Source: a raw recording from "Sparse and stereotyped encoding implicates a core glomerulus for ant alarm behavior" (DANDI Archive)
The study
The authors use two-photon calcium imaging of the antennal lobe, the brain's first smell centre, in living clonal raider ants (Ooceraea biroi). They ask how alarm pheromones are represented across glomeruli and how alike this is between individuals. General odorants and a paraffin oil control were also tested.

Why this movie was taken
It is one of many recordings, from the general odorant experiment; the same ant was also given other odours. The subject is a 60-day-old worker (ObirOrco-QF2, 15xQUAS-GCaMP6s, ie1-DsRed). GCaMP6s in olfactory sensory neuron axons brightens as calcium rises. Propionic acid (48%) was given from 2.3 to 7.3 s. Right antennal lobe; up is lateral, right is anterior, though the picture may be rotated or mirrored. Left panel: fluorescence, dim planes brightened. Right panel: largest dF/F among planes against the first two volumes, black 0% or less to white +357%; falls are not shown. Each frame is a maximum projection of 8 of 33 planes (35-140 µm deep, 15 µm apart), so depths overlap. 40 frames, about 1.2 s apart, 0 to 47.18 s; 0.385 µm per pixel. Sideways shifts were corrected per plane; depth drift was not, and movement can cause speckle, patches or bright edges at right. Bleaching was not corrected.

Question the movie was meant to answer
Does fluorescence in the antennal lobe change around the propionic acid stimulus and, if so, where, when and for how long?

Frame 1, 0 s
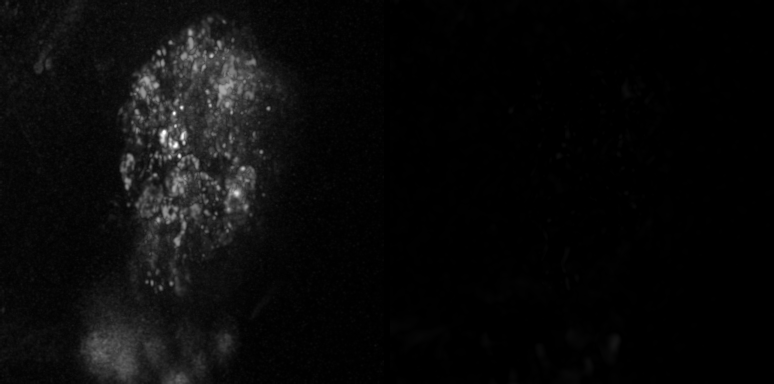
The antennal lobe here is at rest, about two seconds before odour arrives. Olfactory sensory neurons in the antenna send axons into this lobe, where those sharing a receptor generally converge on one glomerulus, a small knot of synapses with projection neurons and local interneurons. Clonal raider ants have roughly 500 glomeruli, an expansion linked to social chemical communication. Because the Orco promoter drives GCaMP6s, the signal reports calcium in the axon terminals of odorant-receptor neurons, the input to the lobe; projection neurons are not labelled. Odour binding opens receptor-Orco channels, spikes travel to the terminals, and calcium entry there triggers transmitter release.

The labelled terminals pack the oval lobe as many small, closely set clusters, some ringed like glomerular outlines. Their uneven brightness probably reflects axon density, expression and resting calcium together, so it does not rank activity. The diffuse glow on the medial side lies outside the lobe and cannot be assigned to these axons.

dF/F is almost blank, as expected since this volume helps define the baseline. Propionic acid will test which inputs respond. In other insects many acids are detected by Ir8a-dependent ionotropic receptors, without Orco (PMC12193925), so part of the acid signal may be invisible here. Even so, a response is plausible: in other ants of this line, at two weeks and at two months old, propionic acid excited at least one identified glomerulus (PMC11265976).

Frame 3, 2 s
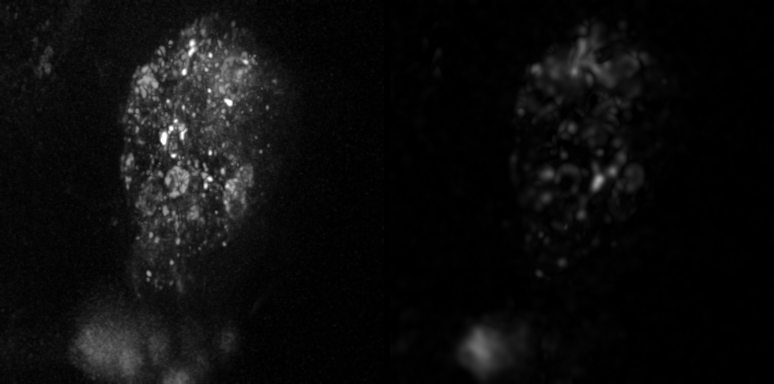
The brain has most likely shifted in depth at about the nominal odour onset, so a calcium response by the receptor axons cannot yet be separated from movement. After a nearly blank second volume, dF/F appears abruptly across the lobe as scattered spots, crescents and a diffuse lateral patch. Over the same step the resolved anatomy changes: a rounded glomerulus-like cluster comes into view in the medial half, while the elongated cluster at the posterior edge fades. Calcium entry could brighten terminals, but it would not swap one set of structures for another. The medial glow outside the lobe rises too, which also favours movement. The change also comes within about a second of the acid's nominal start, leaving little time for delivery.

In this kind of preparation the ant is glued down and its antennae are held under parafilm (PMC11265976), so large head or antennal movements are unlikely. Straining muscles, gut pumping or haemolymph flow could still move the brain, whether provoked by this pungent acid or spontaneous. Some axons could be responding underneath, for example at the strongest spot in the medial half, which gains about 170%; a signal that stayed with one glomerulus while the anatomy held still would support that. Against it, that spot was already bright before any odour in this ant's ethylpyrazine trial, when the rounded cluster was also in view.

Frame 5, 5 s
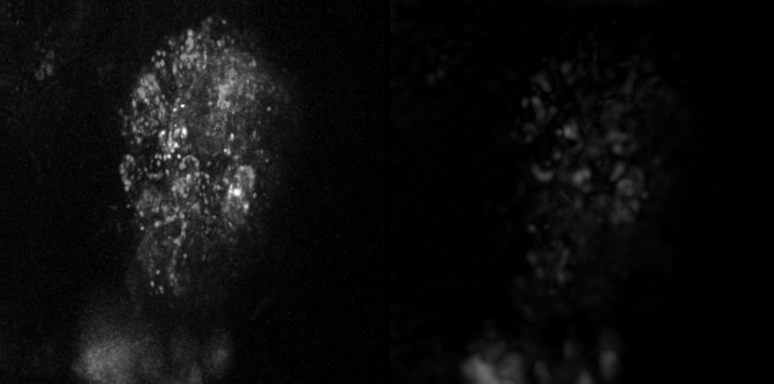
The receptor axons still give no clear odour response in mid-stimulus, because the brain appears to move in depth a second time. The lobe first held almost the same anatomy for one more volume, while two small spots on the posterior side of its medial half and a crescent in the large anterior cluster grew brighter. That could be calcium entering a few sets of terminals, but the glow outside the lobe was also changing, so continuing drift is equally plausible.

By 5 s the rounded medial cluster has broken up, the elongated posterior-edge cluster is distinct again, and the lateral patch and strongest medial spot are gone. GCaMP6s usually decays over a second or more, and the odour is still on, so such an abrupt loss argues that much of the earlier signal was movement.

The anterior cluster is the best remaining candidate: it stays recognisable and now has a brighter core, though its dF/F pattern shifts between volumes. The ant is probably still moving, whether provoked by the acid or not.

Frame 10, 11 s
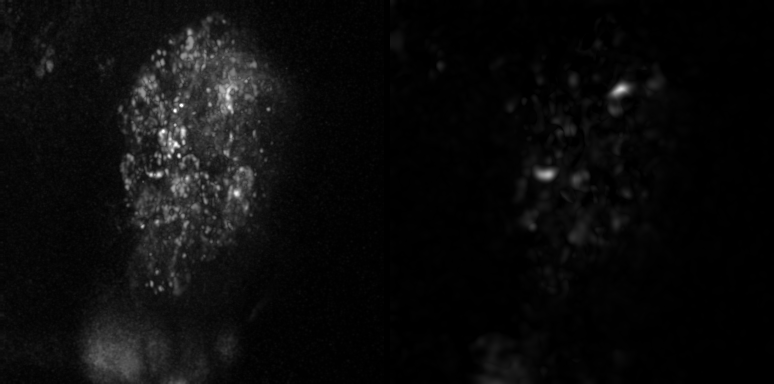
Two small groups of receptor axon terminals now stand out as the best candidates for a calcium response, though neither is secure. A crescent in the posterior half of the lobe, about halfway between its lateral and medial edges, brightens from about 60% dF/F at 5 s to 150% at 7 s, peaks near 215% around 10 s and dims only slightly by 11 s. A second focus in the anterolateral lobe appears at 7 s, about when the odour ends, and reaches about 215% by 11 s, still rising. Both stay in place while nearby clusters keep their form and the mottled dF/F elsewhere fades, which favours local calcium entry over abrupt movement, though slow depth drift could contribute.

The crescent is not a simple new onset. The same place already held a spot near 190% at 4 s, which dropped as the anatomy changed at 5 s. In a second propionic acid trial of this ant, a spot there was already as bright before the odour and did not rise during it, so sampling depth alone could produce this brightness. The anterolateral focus did not appear around the odour in that trial either, but a different slice may have been in view.

If the signals are calcium, their continuing after odour offset would combine lingering acid, prolonged receptor firing and slow GCaMP6s decay; an offset response is possible for the later focus. The anterior cluster, my earlier best candidate, has lost most of its dF/F, so that signal was probably largely movement.

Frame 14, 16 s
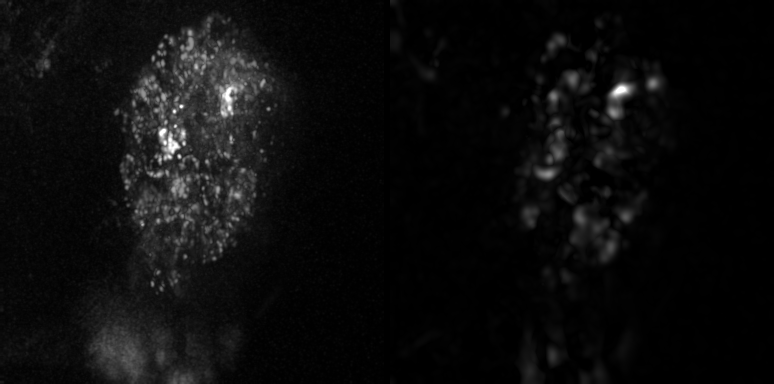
The brain is probably drifting slowly in depth again, so the late brightening of receptor axon terminals cannot be read simply as a growing odour response. From 12 s, weaker dF/F patches build up over much of the lobe, including its medial half and a chain just lateral to the posterior crescent. A small third focus appears at the lobe's anterior edge, beyond the anterolateral one, at 11 to 12 s and soon levels off near 130%. The large anterior cluster meanwhile loses its bright core and outline by 16 s, and the glow outside the lobe rises and then changes pattern, neither of which calcium in these axons would explain.

The two main candidates now diverge. The crescent holds until 15 s and then drops from about 220% to 150%, as calcium clearance might produce, although its neighbours change in the same step. The anterolateral focus keeps its place but spreads medially into a bent pair of limbs. It is still brightening, past 300%, nearly 9 s after odour offset. Lingering acid or prolonged firing could sustain such a signal, but a continued climb with a growing outline is unusual for receptor terminals and fits more of the cluster entering the sampled planes. Return to baseline with stable anatomy would favour calcium.

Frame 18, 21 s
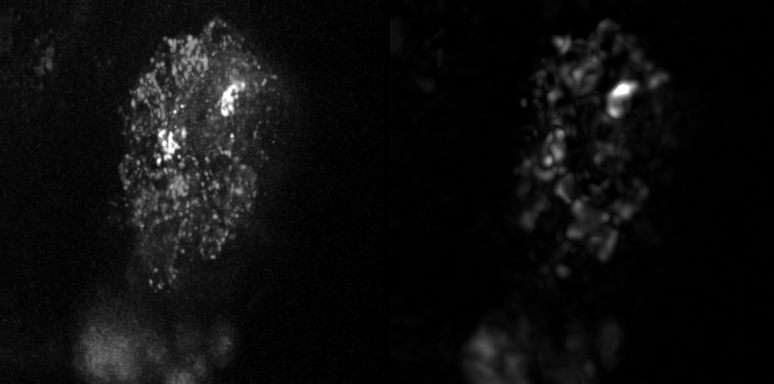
The brain most likely moves in depth once more, between 19 and 21 s, and both candidate responses change with it. Until then the lobe's anatomy is nearly steady, yet the posterior crescent re-brightens at 18 s to about 270% dF/F, almost 11 s after odour offset, before weakening at 19 s and falling to about 100% by 21 s. A separate small mid-lobe spot flares in the same 18 s volume and fades along with it. My reading of the crescent's dimming at 16 s as possible calcium clearance therefore looks wrong: a signal that falls, rebounds with an unrelated spot and then drops as its structure leaves the fluorescence image fits small depth movements better, although renewed firing cannot be excluded.

The anterolateral terminals stay on a plateau through 19 s, then look larger and brighter at 21 s. Because terminals at the lateral end of the lobe come into view in that same step, and lace-like dF/F spreads over the lobe, this gain is probably more of the cluster entering the sampled planes. The glow outside the lobe has also risen. Sustained calcium may still underlie the plateau, but there is no clear return to baseline.

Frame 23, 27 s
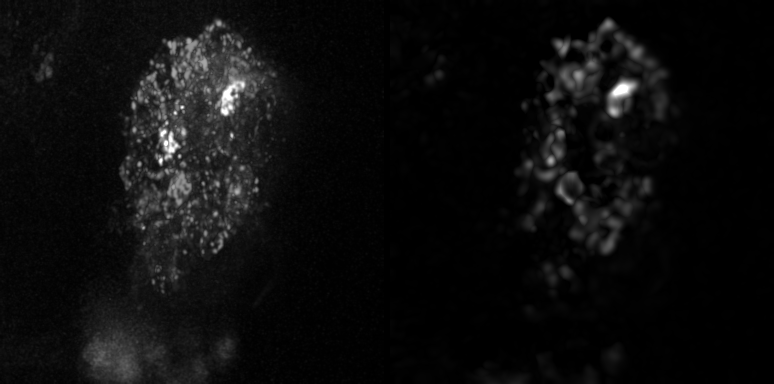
The anterolateral receptor terminals stay bright without visible decay almost 20 s after odour offset, far longer than GCaMP6s clearance alone would take. Their lateral end holds near-peak dF/F, while the medial end becomes more hoop-shaped from 23 s, as if a slightly different slice of the cluster were being sampled. Either these axons keep firing, perhaps because acid lingers in the antenna, or the brain has settled at a new depth that leaves a lasting offset from the baseline volumes.

The rest of the lobe supports some continuing slow drift. Just medial to the posterior chain, a rounded, glomerulus-sized patch fills out from an edge at 21 s to a disc by 25 to 27 s, and its cluster becomes more distinct in fluorescence. The broader patch medial to it breaks up meanwhile. So late and gradual a gain is probably terminals entering the sampled planes, although delayed calcium entry is possible. The glow outside the lobe rises and falls between volumes, so small movements probably persist too.

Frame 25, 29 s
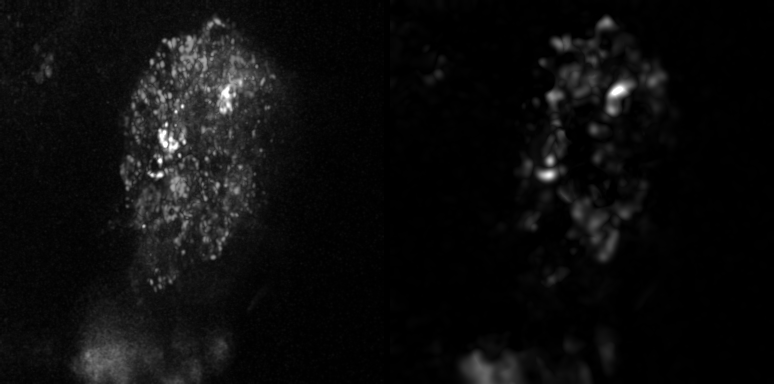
The brain most likely shifts in depth again between 28 and 29 s, and the posterior crescent of receptor terminals, which had stayed weak since 21 s, rebounds with it. The crescent is already brightening at 28 s, from about 100% dF/F to 175%, while the anatomy is nearly unchanged, then reaches about 250% at 29 s as a bright-edged ring sharpens at the same place in fluorescence. The small mid-lobe spot that flared with it at 18 s brightens with it again. In that step the neighbouring disc-shaped patch collapses to a faint remnant, the bright cluster just lateral to the crescent changes shape, and the glow outside the lobe rises sharply. Loss of the disc within about a second supports my reading that it reflected terminals entering the sampled planes.

A fresh burst of firing more than 21 s after odour offset is possible but less likely. Alternatively, the crescent's axons may hold lasting calcium that shows only when this slice is sampled.

The anterolateral terminals narrow and look less filled in fluorescence, yet their lateral limb keeps high dF/F. They tolerate this shift better than the disc, so sustained calcium remains possible, though unproven.

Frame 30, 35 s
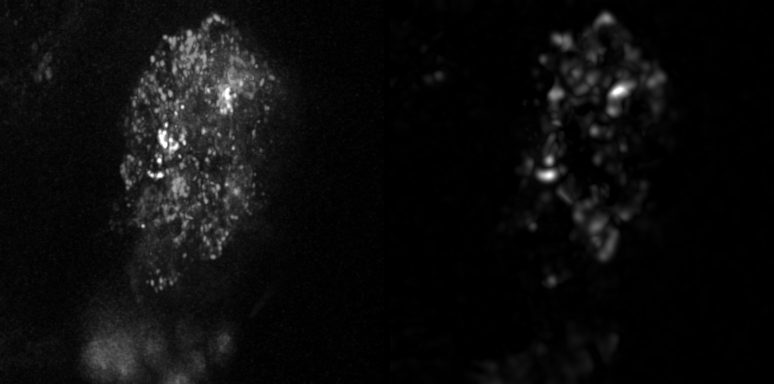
The receptor axon terminals settle into a nearly fixed pattern, with no sign of recovery toward baseline about 28 s after odour offset. The posterior crescent, which rebounded at 29 s, stays bright for the next six seconds, and the anterolateral terminals keep their strong lateral limb. A brief burst of firing at 29 s should have faded noticeably by now as calcium cleared and GCaMP6s relaxed, so that explanation weakens further. Either these axons are firing tonically, or the brain is resting at a depth that differs from the baseline volumes.

The second is more likely, because the weaker lateral lacework and the medial chain of patches persist too, and the clusters barely change form. Around 31 to 33 s the lacework and a patch just medial to the crescent strengthen while a small mid-lobe patch fades; by 35 s these changes have largely reversed, as a small back-and-forth movement would produce. Sustained calcium in the two foci remains possible, but nothing here links it to propionic acid.

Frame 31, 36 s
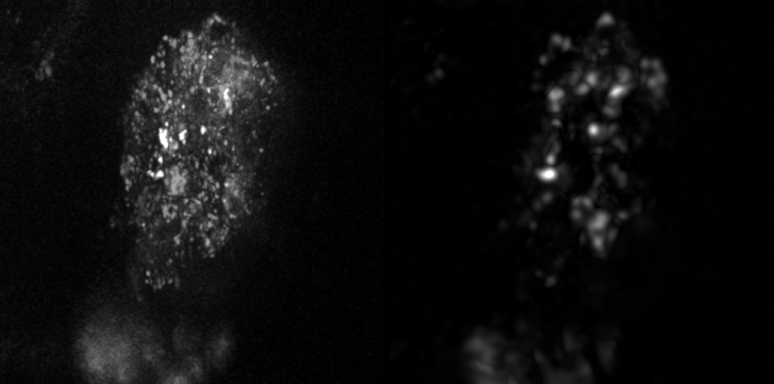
The brain most likely shifts in depth again, ending the steady spell, because receptor terminals change form across the lobe within about a second. Two compact mid-lobe clusters become bright in fluorescence, the curved cluster lateral to the posterior crescent narrows, and the anterolateral terminals thin to a streak. The glow outside the lobe also rises on its posterior side.

Only one of the two mid-lobe clusters, the more anterior, gains strong dF/F, from about 90% to 215%. The other stays dark there, so it is no brighter than in the baseline volumes and has probably just come back into the sampled planes. The first could be new calcium entry, but its appearance in the same step, 29 s after odour offset, makes movement likelier.

The anterolateral focus shrinks and dims from about 290% to 200%, more plausibly by losing part of its slice than by clearing calcium. The posterior crescent goes the other way: it rounds into a compact spot and rises to about 310%, its highest value so far. A receptor response peaking this late, in step with an anatomical change, is hard to tie to the acid; sampling more of the same terminals explains it better.

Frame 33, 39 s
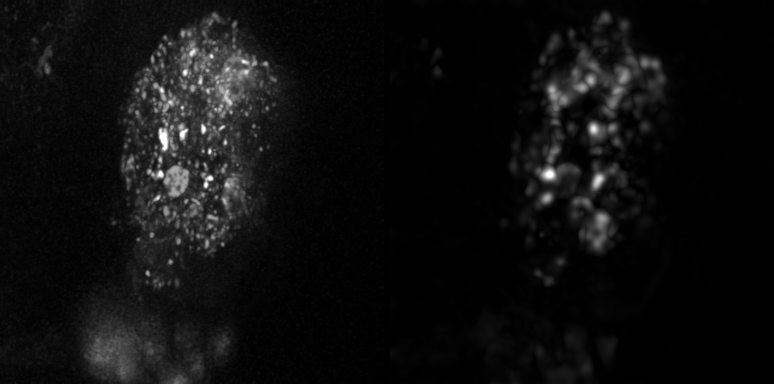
The brain most likely keeps drifting in depth, and the lobe now returns toward the slice it showed at 2 to 4 s, more than 30 s after odour offset. Just anterior to the posterior crescent, a ragged patch of terminals resolves into a sharply outlined, rounded cluster, probably one large glomerulus and the same one seen at 2 to 4 s. Its dF/F is only a faint dome along its border, as expected when an edge moves into view rather than when all its axons load with calcium.

The small foci of 4 s come back with it. Farther anterior, the group that had been the strongest spot then climbs stepwise from almost nothing at 35 s to about 240% dF/F, and a spot medial to the crescent climbs to about 165%; both lie where they lay at 4 s. The whole dF/F map resembles that of 4 s much more closely now than at 35 s. Because no odour was given in between, this argues strongly that the burst of dF/F at odour onset was largely depth movement rather than calcium entry. Chance firing of the same terminals is far less likely. The dF/F of the glow outside the lobe has meanwhile collapsed by 38 s.

The anterolateral terminals lose their bright streak and nearly all of their distinct dF/F peak, so their long plateau now looks still less like sustained calcium. The crescent and the anterior mid-lobe focus hold fairly steady, leaving lasting calcium possible there but not tied to propionic acid.

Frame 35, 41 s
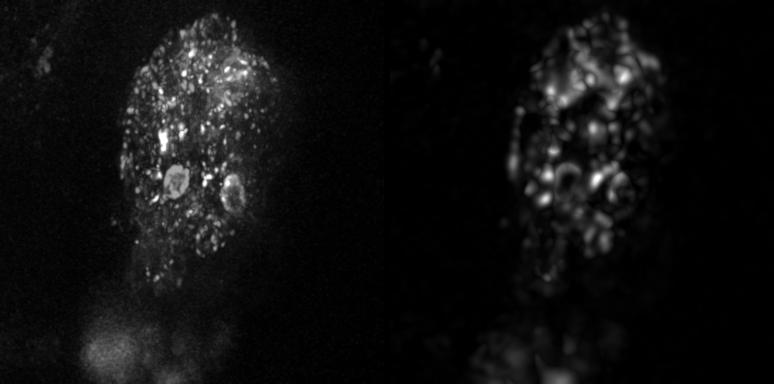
The brain most likely jumps in depth again between 40 and 41 s, because receptor terminals are resampled across the lobe after a nearly unchanged volume. In the anterior half, a diffuse group of terminals sharpens into a large oval with a bright rim, probably the anterior cluster that lost its outline by 16 s. The rounded cluster beside the posterior crescent turns from a disc into a ring with a dark core. In both, dF/F follows mainly the rim, as a shifted glomerular border would produce, whereas calcium filling all the terminals should brighten the whole cluster. Meanwhile the medial patch breaks into pieces and a thin strip lights along the posterior edge. Rimmed clusters and paired posterior spots make this volume the closest match yet to 4 s, so the lobe has moved still nearer to that slice.

The anterior mid-lobe focus now dims in fluorescence and dF/F in the same step, which weakens the case I left open for lasting calcium there. At the anterolateral end, the site of the long plateau stays weak, near 115%, while a separate spot a few micrometres farther lateral jumps from about 145% to 270%. These are more likely different terminals entering the slice than the old focus firing anew 34 s after odour offset. The crescent shrinks slightly but persists, and the spot medial to it brightens.

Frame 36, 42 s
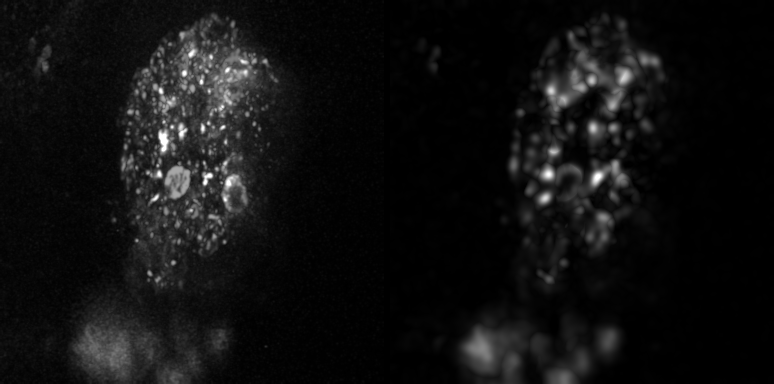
The brain is probably still moving slightly in depth, because the large glomerulus-like clusters change their internal form again while the smaller terminal groups around them hold. The rounded cluster's dark core partly fills in with streaks in fluorescence, yet its dF/F stays a hollow hoop. In the anterior oval, the dF/F along the posterior rim breaks up and the brighter pieces now lie toward its lateral end. Calcium entering all the terminals of one glomerulus should not rearrange its outline like this within about a second. The medial patches merge into a single ring-like group, the posterior-edge strip fades, and the glow outside the lobe rises sharply in several places, all consistent with renewed movement.

The bright terminals on the posterior side of the rounded cluster, and the anterolateral focus, are almost unchanged. Lasting calcium there remains possible, but so does a lasting depth offset, and 35 s after odour offset nothing ties them to propionic acid.

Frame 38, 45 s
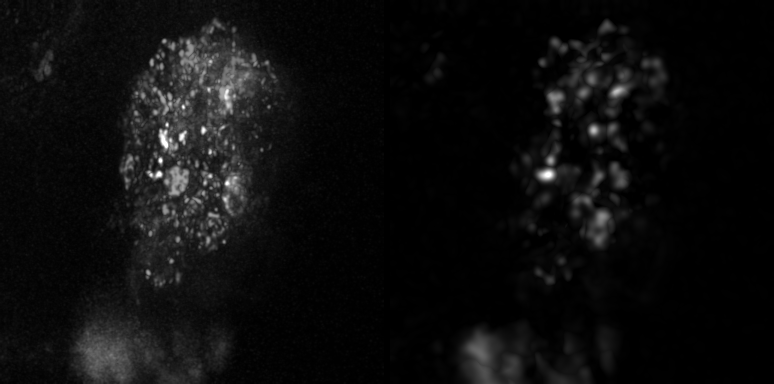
The brain most likely jumps in depth again between 44 and 45 s, resampling receptor terminals across the lobe after a volume of only minor change. The rounded cluster beside the posterior crescent shrinks from a smooth oval to a lobed patch, the anterior oval loses its crisp rim, and the glow outside the lobe changes pattern.

The two bright terminal groups on the posterior side of the rounded cluster now part ways. The more lateral, at the crescent's site, becomes the strongest dF/F focus, while the more medial falls from about 220% to 50% within about a second, faster than GCaMP6s normally decays, and nearly vanishes in fluorescence. The strong spot on the anterior side of the rounded cluster drops in the same step, from about 250% to 95%. I treated the posterior pair together as possible lasting calcium at 42 s; the medial one now looks mostly like sampling. All the foci that had returned from the 4 s pattern except the crescent's are thus lost together, as leaving that slice would produce.

The far anterolateral spot fades while the site of the long plateau brightens again, from about 115% to 175%, as an elongated focus matching a newly sharp fluorescent streak. That terminal group is probably sliding back into view.

The anterior mid-lobe focus holds its place, so lasting calcium remains possible there. But 38 s after odour offset, neither it nor the brightened posterior group can be tied to propionic acid.

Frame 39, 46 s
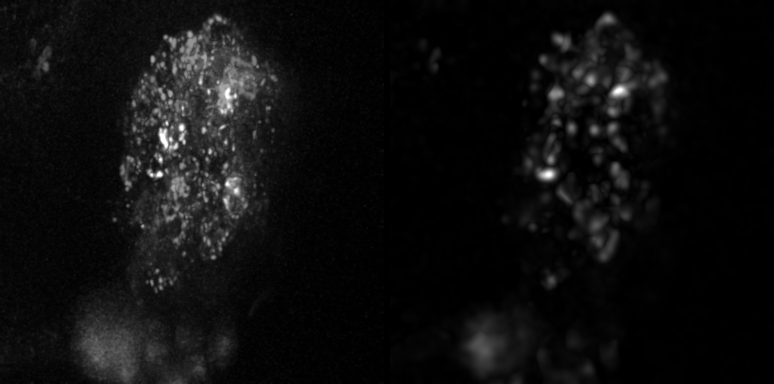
The brain most likely moves in depth again, bringing the lobe back toward the slice it held before 36 s, because receptor terminals across it change form together almost 39 s after odour offset. The dF/F map now resembles that of 35 s more closely than that of the preceding volume. The lobed remnant of the rounded cluster blurs into a diffuse patch, the anterior oval regains a sharp rim, and the medial dF/F patch breaks into streaks. The glow outside the lobe is also rearranged.

The elongated anterolateral focus, at the site of the long plateau, climbs from about 175% to 270% as its fluorescent cluster broadens. Its strength has now gone and come back with the slice, which makes the earlier plateau look largely like a depth offset rather than sustained firing. Calcium that shows only at this depth remains possible, but no odour accompanies the return. The anterior mid-lobe focus dims markedly in this step while a smaller spot appears just posterior to it, which weakens the lasting calcium I left open there at 45 s.

The posterior group keeps its strong dF/F, although its separate spots now form a curved band in fluorescence. With the recording nearly over and no stable return to baseline, no response can be securely assigned to propionic acid; the foci emerging at 7 to 11 s remain only candidates.

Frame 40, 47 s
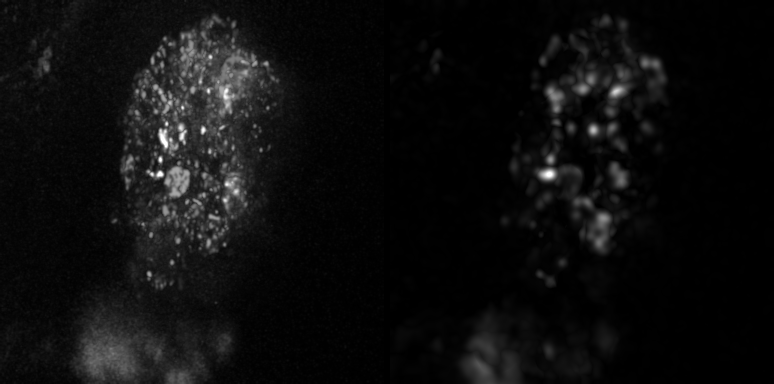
The brain most likely shifts in depth once more, ending the recording almost 40 s after odour offset without a return to baseline. Next to the bright posterior group, the blurred patch becomes a sharply outlined, rounded cluster again, with only a faint dome of dF/F along its border, much as at 39 s. The same glomerulus-like structure coming back with the same weak border signal fits a brain moving back and forth far better than repeated calcium entry. The whole dF/F map now matches that of 36 to 38 s better than that of a second ago. In the same step the anterior oval loses its rim, the medial streaks become ring-like, an arc of terminals brightens at the anterolateral edge, and the glow outside the lobe changes pattern.

The posterior group keeps its strong dF/F although its curved band separates into spots, so lasting calcium in those axons is possible but unproven. The small mid-lobe spot regains what it lost, from about 105% to 175%, while the elongated anterolateral focus drops by about a third.

Overall, fluorescence changes began around the stimulus, but movement overlaps them throughout; the foci of 7 to 11 s remain unconfirmed, and neither rose around the stimulus in this ant's second propionic acid trial, though that trial sampled partly different depths. This does not show that the ant cannot smell propionic acid: other ants of this line do respond to it (PMC11265976), small responses could be hidden, and Orco-independent neurons were not labelled.

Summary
In this ant's antennal lobe, axons of Orco-expressing olfactory neurons deliver odour information to glomeruli. Spikes bring calcium into their terminals, driving transmitter release and brightening GCaMP6s. The lobe was quiet at 0 s. At 2 s, about when propionic acid was switched on, scattered dF/F rose while clusters of terminals swapped in and out of view, most likely because the brain moved in depth. From 7 to 11 s, a posterior crescent and an anterolateral focus brightened while nearby anatomy held fairly steady, making them the best candidates for calcium entry. Neither recovered cleanly. The crescent's site was already bright at 4 s, fell at 5 s, peaked near 215% at 10 s and 270% at 18 s, dropped to about 100% by 21 s, rebounded at 28 to 29 s and stayed at 210% or more to the end, highest at 36 s. The anterolateral focus climbed to a plateau that lasted until about 35 s, fell away by 38 s and partly returned at 45 to 46 s. From 36 s repeated depth shifts resampled the lobe. At 39 to 44 s the rounded cluster and the small bright foci of 4 s came back without any odour, and at 46 s the lobe briefly resumed the pattern of 35 s.

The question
The movie answers this partly. Fluorescence does change around the stimulus, first at 2 s across much of the lobe, but the anatomy changes too. The dF/F map of 4 s is largely reproduced at 39 to 44 s (correlation up to 0.70, against 0.23 to 0.41 from 5 to 35 s), so that onset is probably movement. The most odour-like changes are the posterior crescent (from 5 to 10 s) and the anterolateral focus (from 7 s, still rising at 16 s). Neither behaves as a secure response. The crescent rises and falls together with a separate mid-lobe spot, and in a second propionic acid trial of this ant its site was equally bright before odour and did not respond. The anterolateral focus did not rise around the stimulus in that trial, although the slice may have differed. Both remain bright at 35 s, about 28 s after offset, so duration cannot be measured. A secure propionic acid response is therefore not shown, nor is its absence: other ants of this line do respond to this acid (PMC11265976), small responses could be masked and Orco-independent neurons were unlabelled.

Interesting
1. The first apparent brain shift comes at about odour onset. The same ant's second propionic acid trial shows a smaller shift at 2 s and its ethylpyrazine trial a large one at 5 s. In this kind of preparation the ant is glued and its antennae are restrained (PMC11265976), so straining, swallowing or gut pumping is more likely than antennal movement; a change in airflow is another possibility. Confidence is low to moderate, because shifts recur long afterwards. Filming the mouthparts and body during repeated acid, paraffin oil and no-odour trials would test this.

2. The rounded cluster and the anterior oval sometimes appear as bright rims around darker interiors (41 s). Receptor terminals may concentrate in the outer shell of these large glomeruli, as in honeybees, where stained receptor axons branch mainly in the outer regions of glomeruli (PMC4148592). Confidence is moderate for the rims and low for their cause, because slice depth changes them. High-resolution stacks with synaptic and projection neuron labels would show the layering.

3. The posterior terminals form a strong focus at 4 s, at 10 to 18 s and from 29 s to the end. These axons could fire tonically or hold calcium for a long time, but a lasting depth offset is more likely, since a spot at the same place reached this brightness before odour in another trial. Confidence in prolonged activity is low. Faster, finely spaced volumes registered to a calcium-independent marker in the same axons, with longer recording, could separate the two.

